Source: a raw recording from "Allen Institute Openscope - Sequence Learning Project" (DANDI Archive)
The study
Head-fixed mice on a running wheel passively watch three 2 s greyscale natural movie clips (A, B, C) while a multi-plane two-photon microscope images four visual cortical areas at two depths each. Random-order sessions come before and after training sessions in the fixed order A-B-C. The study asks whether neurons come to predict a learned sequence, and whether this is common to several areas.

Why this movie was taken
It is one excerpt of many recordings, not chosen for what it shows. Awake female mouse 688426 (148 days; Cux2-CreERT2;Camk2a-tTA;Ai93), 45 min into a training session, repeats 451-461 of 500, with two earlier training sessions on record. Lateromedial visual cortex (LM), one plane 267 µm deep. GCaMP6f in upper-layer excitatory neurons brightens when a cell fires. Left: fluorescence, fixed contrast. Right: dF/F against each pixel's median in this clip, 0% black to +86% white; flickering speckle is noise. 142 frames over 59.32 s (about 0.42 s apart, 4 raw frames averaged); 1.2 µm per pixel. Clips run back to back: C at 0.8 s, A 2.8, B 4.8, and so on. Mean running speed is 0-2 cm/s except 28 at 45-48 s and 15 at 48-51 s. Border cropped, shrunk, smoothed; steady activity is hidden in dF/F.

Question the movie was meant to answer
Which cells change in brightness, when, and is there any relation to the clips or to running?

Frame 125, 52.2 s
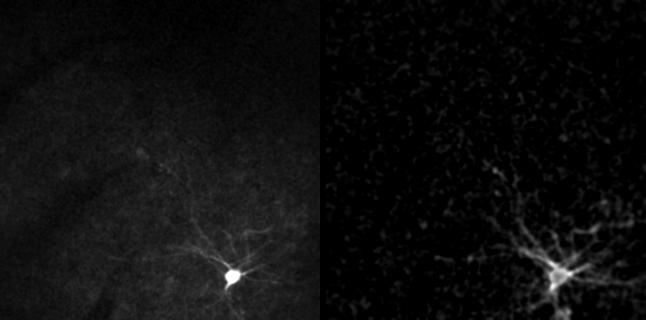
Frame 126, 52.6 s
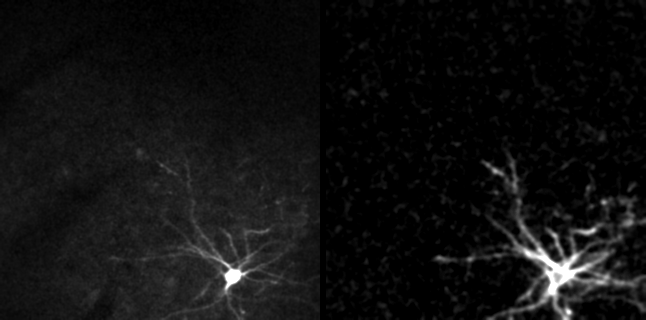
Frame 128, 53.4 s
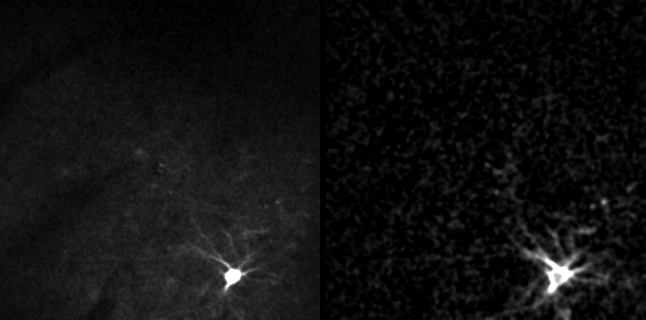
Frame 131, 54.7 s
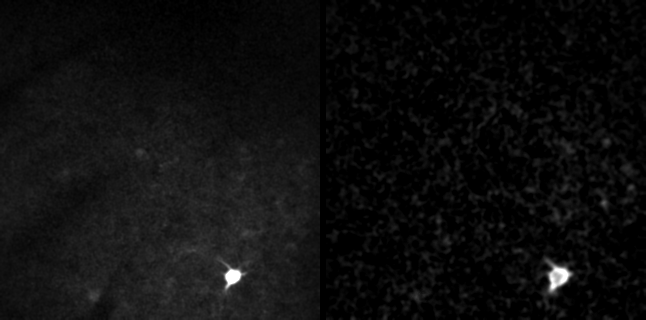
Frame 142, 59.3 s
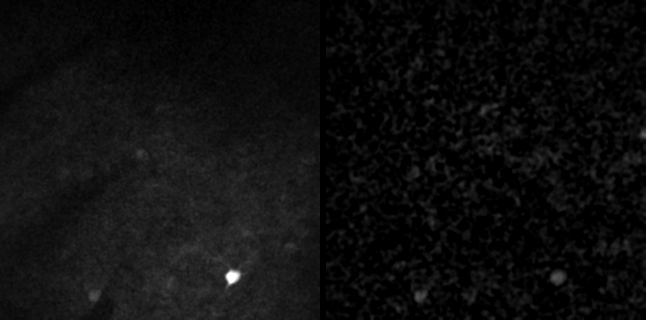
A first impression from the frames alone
Calcium stays high in the soma for about 3 s while the dendrites empty within about 2 s. Seen: after the peak at 52.6 s the long branches break up by 53.4 s and only stubs remain by 54.3 s, yet the soma stays near its peak until about 55.5 s and is still raised at 59.3 s. After bursts 1 and 2 the same soma had halved within about 2 s. Known: spikes that back-propagate should keep reloading proximal dendrites, and buffering by the indicator should slow all three decays alike. Inference: continued strong spiking alone and buffering alone both fit poorly. A somatic or nuclear calcium source (for example release from the endoplasmic reticulum), reduced extrusion after a larger load, or weak spiking that no longer invades the dendrites visibly are possible. The burst also follows the running bout by about a second, so neuromodulatory state is a further candidate. The notes treat this as load or longer firing and do not use the soma-dendrite dissociation.

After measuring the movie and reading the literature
Cell bodies hold calcium longer than their branches
One very bright nerve cell stayed bright in its body for seconds after its branches dimmed, but it did so after all three of its bursts, a cell in another mouse does the same, and the striking flat top after the third burst is probably a brightness limit in the data plus a longer burst.

A neuron in LM flared three times, lighting soma and dendrites. After the third flare (52.6 s) the long branches dimmed within about 2 s while the soma stayed bright. That is in the pixels: at 56.0 s the soma is still 61-70% above baseline, dendrite 7-12 px away is at 5% and farther parts near zero, without lateral drift.

The dissociation is not special to this flare. It occurs in 3 of 3 bursts: after the first two, the soma rim took 1.2-1.4 s to halve against about 0.5 s in dendrites, faster farther out. In a second, stationary mouse one bright cell's soma outlasted its dendrites in 9 of 9 events. Two cells were counted, so no wider rate is claimed. Slower somatic kinetics are already in print (also).

The flat top is probably a ceiling (about 70%). Core brightness is constant for four frames although below the display limit. Between frames 128 and 129, 28 of 29 core pixels repeat to within one grey level, against none in 13 pairs of the earlier bursts. Core spread is below all 41 scaled quiet pairs in 6 of 6 plateau pairs. Saturated indicator should keep photon noise. Against this, the larger core+mid area passes in only 3 of 6 pairs, two later pairs are also unusually quiet, and brightness is not uniform across the core. Whether recording or movie-making imposed the limit is untested. Averaging four frames, smoothing and fixed display limits could hide clipping and shape the plateau, but not the soma-dendrite difference itself; the excerpt ends before full decay.

The dendrites also say the third burst lasted longer. Proximal dendrite fell to 47-65% per frame after earlier flares, but held 80-94% at first and 87-93% again until 55.1 s, and neighbouring background did not. Continued firing is the simplest inference; no spikes were recorded. A simple filter of this signal, fitted to the earlier bursts, predicts a core peak above the ceiling and nearly the observed tail; single-burst fits bracket it.

Against my reading: the rim is later than both fits predict, dendrite 7-12 px out under-predicts in 4 of 4 fits, and the filter generalises roughly between bursts 1 and 2. Load-dependent slowing, or spikes that barely invade dendrites, may add to the tail. Store release is not required, but cannot be tested here; nor can a running effect from one event.

Verdict: a real, known kind of soma-dendrite difference; its plateau is mostly a longer burst and a probable ceiling. The full raw recording, checked for a hard maximum, would settle that.

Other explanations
1. Weak firing that invades only proximal dendrites, to 55-56 s. For: proximal shoulder, rim late. Against: nothing measured excludes it; no spikes recorded. About 35% as a contributor.
2. Load-dependent slowing (extrusion or indicator buffering). For: late tau in core 3.0-3.3 s against 1.8-2.5 s, rim 2.0-2.2 against 1.4-1.7 s; under-prediction from 7-12 px. Against: core tail lies between the two single-burst predictions from 3-7 px. About 30% as a contributor.
3. Indicator saturation as the cause of the flat top. For: estimated fluorescence not uniform across the core, ceiling fit failed. Against: photon noise should remain, yet core spread is below 41 of 41 scaled quiet pairs in 6 of 6 plateau pairs. About 20%.
4. Somatic or nuclear store release. For: centre fades last (core 48, rim 45% at frame 138). Against: centre need not outlast its prediction; the slow soma is present in all bursts. Not directly testable. About 5%.
5. Running or neuromodulatory state. For: burst 3 follows running. Against: n = 1; dissociation also in bursts 1-2 and in 9 of 9 events in a stationary mouse. About 4% as cause of the dissociation.
6. Movement: lateral drift at most 0.1 px; depth untestable. About 2%.

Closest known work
Nearest: PMC6974354 (Francioni 2019; opened): awake mouse V1 layer 5, GCaMP6. States that rise and decay of calcium events were slower in soma than in dendrites, cites buffering of compartments for different decay times, and finds low-frequency back-propagating spikes attenuate with distance. Differs: apical tuft of layer 5; filled-nucleus cells excluded (here the bright centre suggests one, inference). Left as new: only the size of the third-burst tail in one cell, largely accounted for.
PMC6821494 (Kerlin 2019; opened): motor cortex; corrects for different decay of back-propagated transients in soma and dendrites, simulates distance-dependent decay at 30 µm scale. Same: graded decay. Differs: area, task.
PMC1950097 (opened): no measurable nuclear-envelope barrier to calcium in hippocampal neurons; bears on the nuclear rival.
PMC8060029 (opened): GCaMP6 with recorded spikes in layer 2/3; bursts over 5 spikes and nucleus-filled cells excluded, so does not cover this case.
PMC5604087 (opened): aberrant events in such lines (Cux2;Camk2a;Ai93 1 of 7 mice); brief and widespread, unlike this.
PMC2262942 (opened): GCaMP2 kinetics; background only.

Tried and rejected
Left-panel soma traces: clipped at 13,000 units, so right-panel dF/F was used. Exact constant-ceiling fit: implausible negative damping constant, so the level (about 18,700) is approximate. Noise against brightness over the wider soma: mixed (85 units in one plateau pair, 21-61 in others), replaced by comparison with quiet frames, which is clear in the core and mixed in core+mid. Automatic soma peak finding gave duplicate saturated pixels; its counts were not used. Glare as source of the proximal tail: rejected. First scripts failed; two searches on nuclear filling gave nothing closer.

